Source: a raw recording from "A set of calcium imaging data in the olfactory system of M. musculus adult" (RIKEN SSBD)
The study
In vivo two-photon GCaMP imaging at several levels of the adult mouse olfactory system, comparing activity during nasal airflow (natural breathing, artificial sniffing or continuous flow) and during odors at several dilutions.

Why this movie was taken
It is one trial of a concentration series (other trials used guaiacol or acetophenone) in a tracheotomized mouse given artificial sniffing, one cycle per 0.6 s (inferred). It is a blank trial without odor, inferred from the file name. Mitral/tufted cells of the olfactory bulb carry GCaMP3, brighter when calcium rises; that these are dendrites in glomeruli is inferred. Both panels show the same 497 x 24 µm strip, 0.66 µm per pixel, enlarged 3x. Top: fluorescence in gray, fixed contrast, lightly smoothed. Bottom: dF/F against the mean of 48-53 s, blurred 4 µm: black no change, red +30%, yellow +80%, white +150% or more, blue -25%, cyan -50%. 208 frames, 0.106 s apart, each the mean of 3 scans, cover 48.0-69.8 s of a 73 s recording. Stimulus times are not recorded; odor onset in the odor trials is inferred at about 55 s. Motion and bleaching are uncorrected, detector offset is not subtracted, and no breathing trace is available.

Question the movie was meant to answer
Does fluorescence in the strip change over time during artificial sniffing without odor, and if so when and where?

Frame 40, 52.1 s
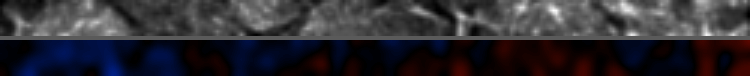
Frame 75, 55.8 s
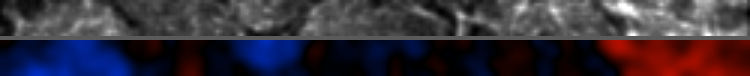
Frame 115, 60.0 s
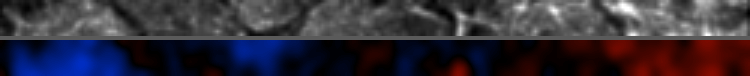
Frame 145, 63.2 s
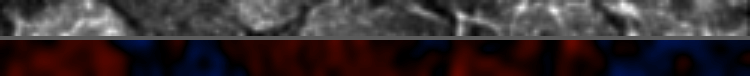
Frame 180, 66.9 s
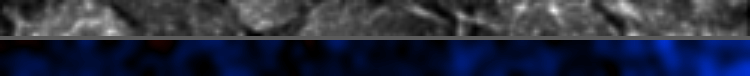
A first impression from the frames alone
A gated response of about 6 s with mixed sign in a presumed blank trial. Frames: the near-end and small rounded glomeruli drop at about 55.5 s. They stay low for about ten sniffs and recover from about 61.2 s, while the far end rises at the onset. The near-end kymograph shows this as a sharp block laid over an otherwise steady sniff rhythm. The earlier notes record that odor responses in this series have the same timetable, and that the far end and centre have the opposite sign with guaiacol and acetophenone. Inference: something gated reached the nose, such as valve air, a flow or pressure step, a different contaminant, or an odor if the trial is mislabelled. If it is flow, glomeruli carry a signed, glomerulus-specific code for a small airflow change. It would also mean that part of each weak-odor response in the series is a valve response.

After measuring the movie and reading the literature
A "no-odor" trial shows an odor-timed response
In one trial labelled as having no odor, some smell-processing regions in a mouse's brain dimmed and others brightened for about six seconds, over the same period as in the odor trials, so something switched on by the apparatus probably reached the nose, but what it was is untested.

What cannot be tested comes first: there is one blank trial, no second blank could be opened, there is no valve, flow or odor log, and the likely source paper could not be read. The cause is therefore inferred.

What is seen is solid for this one trial. The near-end and small round glomeruli lose about a quarter of their fluorescence, the centre falls by about a tenth and the far end rises by about a tenth, from about 55.5 to 61.5 s. In near, small, c1 and far regions, 9 of 9 sniffs in the block lie outside the range of the ten earlier sniffs; in c2, the weakest, 8 of 9 do. The most extreme six seconds of the movie begin at 55.4-55.6 s in 5 of 5 responsive regions, and elsewhere in the unresponsive dark band. Motion, averaging of scans and colour scaling cannot account for it. Sniffing continues beneath: phase moves by 8 degrees or less, while sniff amplitude falls to 0.65 near and rises to 1.13 far.

Responses in 4 of 4 odor movies of the same strip occupy the same window, so a stimulus gated by the apparatus is very likely. The far end falls and centre c1 rises in all 4, the reverse of the blank, so a trace of guaiacol or acetophenone is unlikely. Sustained near and small suppression is shared by 2 of 4, and an early dip by 3 of 4.

I favour a weak, different chemical stimulus: solvent, contamination or a wrong label. The far end is excited and adapts, and far end and c1 respond only from the second sniff. This preference is modest. Near and small glomeruli dip already in the first sniff, the strongest guaiacol also develops its excitation late, and a flow step could change amplitude without phase. Airflow alone is known to alter mitral/tufted activity (PMC3027679; PMC12506969). Cleaner air removing background odor is also open.

The first reader's stronger inferences are not established. A signed code for small airflow changes cannot be separated from a chemical stimulus. A valve component in weak-odor responses is possible in two glomeruli, where the blank and guaiacol 1:8100 traces nearly overlap (r 0.95 and 0.87), but the blank map alone explains 6% of the guaiacol 1:8100 map, against 62% for acetophenone.

The nearest work opened is PMC3027679; what remains new is one odor-timed, signed response in a presumed blank. Blank controls and precautions against contamination are standard (PMC9352350, PMC8059884). The practical lesson is that this trial should not serve as a silent baseline. Repeated blanks, with clean-air lines switched at matched and mismatched flow and odor measured at the port, would settle it.

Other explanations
1. Flow, pressure, humidity or temperature step without odor, about 23%. For: deodorized-air flow alone changes M/T activity (PMC3027679); amplitude changes without phase change, as PMC12506969 reports of Iwata et al. 2017; first-sniff dip in near and small here and in 3 of 4 odor movies. Against: 35% amplitude loss in one region and 13% gain in another, far-end adaptation, far end and c1 not moving in the first sniff.
2. Cleaner air replacing background odor, about 17%. For: mainly suppression, later overshoot in the centre; PMC8059884 attributes some glutamate decreases to clean-air inhalation. Against: far-end excitation; PMC13116878 saw no significant basal change on switching from room to clean air (awake, slow imaging).
3. Spontaneous event, about 6%. Against: 5 of 5 regions align with the odor window. One trial cannot exclude coincidence.
4. Motion, laser, focus or display artefact, about 2%. Against: checks.
How near-end suppression arises (lateral inhibition, receptor inhibition, lost tonic drive) is untested.

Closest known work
Nearest opened: PMC3027679. Deodorized-air flow rate in tracheotomized rats changes M/T firing rate and respiratory pattern cell by cell. Same: no odor, unit-specific change. Differs: deliberate flow change, electrophysiology. Left as new here: only one example of a signed, odor-timed dendritic response in a presumed blank.
PMC12506969 (opened passages): airflow discrimination by the nose; cites Iwata 2017. Differs: behaviour and inhibitory circuits.
PMC13116878 (opened passages): glomerulus-specific basal activity depends on airflow, little on ambient odor. Differs: awake, slow ratiometric imaging.
PMC8059884 (opened passages): M/T suppression usually accompanies reduced glutamate input; clean air passed between trials against extraneous odor. Differs: odor-evoked.
PMC9352350 (opened passages): blank and solvent controls and washing against contamination; blank values not read.
PMC8127944 (opened passages): flow alters M/T responses through the plume; not a blank.
PMC7335155 (abstract only): antagonism in sensory neurons.
PMC6596515 (airflow in the bulb): requested, not available.

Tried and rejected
- My first reading that the blank starts a whole sniff later than the odor trials: withdrawn in part after a check. Near and small dip already in the first sniff; only far end and c1 wait for the second.
- Motion or focus (a first attempt failed on a library argument).
- Laser, detector or bleaching.
- Coincidence with a spontaneous event: window scan, 5 of 5 regions at 55.4-55.6 s; not excluded with one trial.
- Residual guaiacol or acetophenone.
- Weak odor = blank + odor as a simple sum.
- Absolute sniff phase across movies: dropped, since fitted periods differ slightly and phase was referred to time zero.
- A second blank: not available.

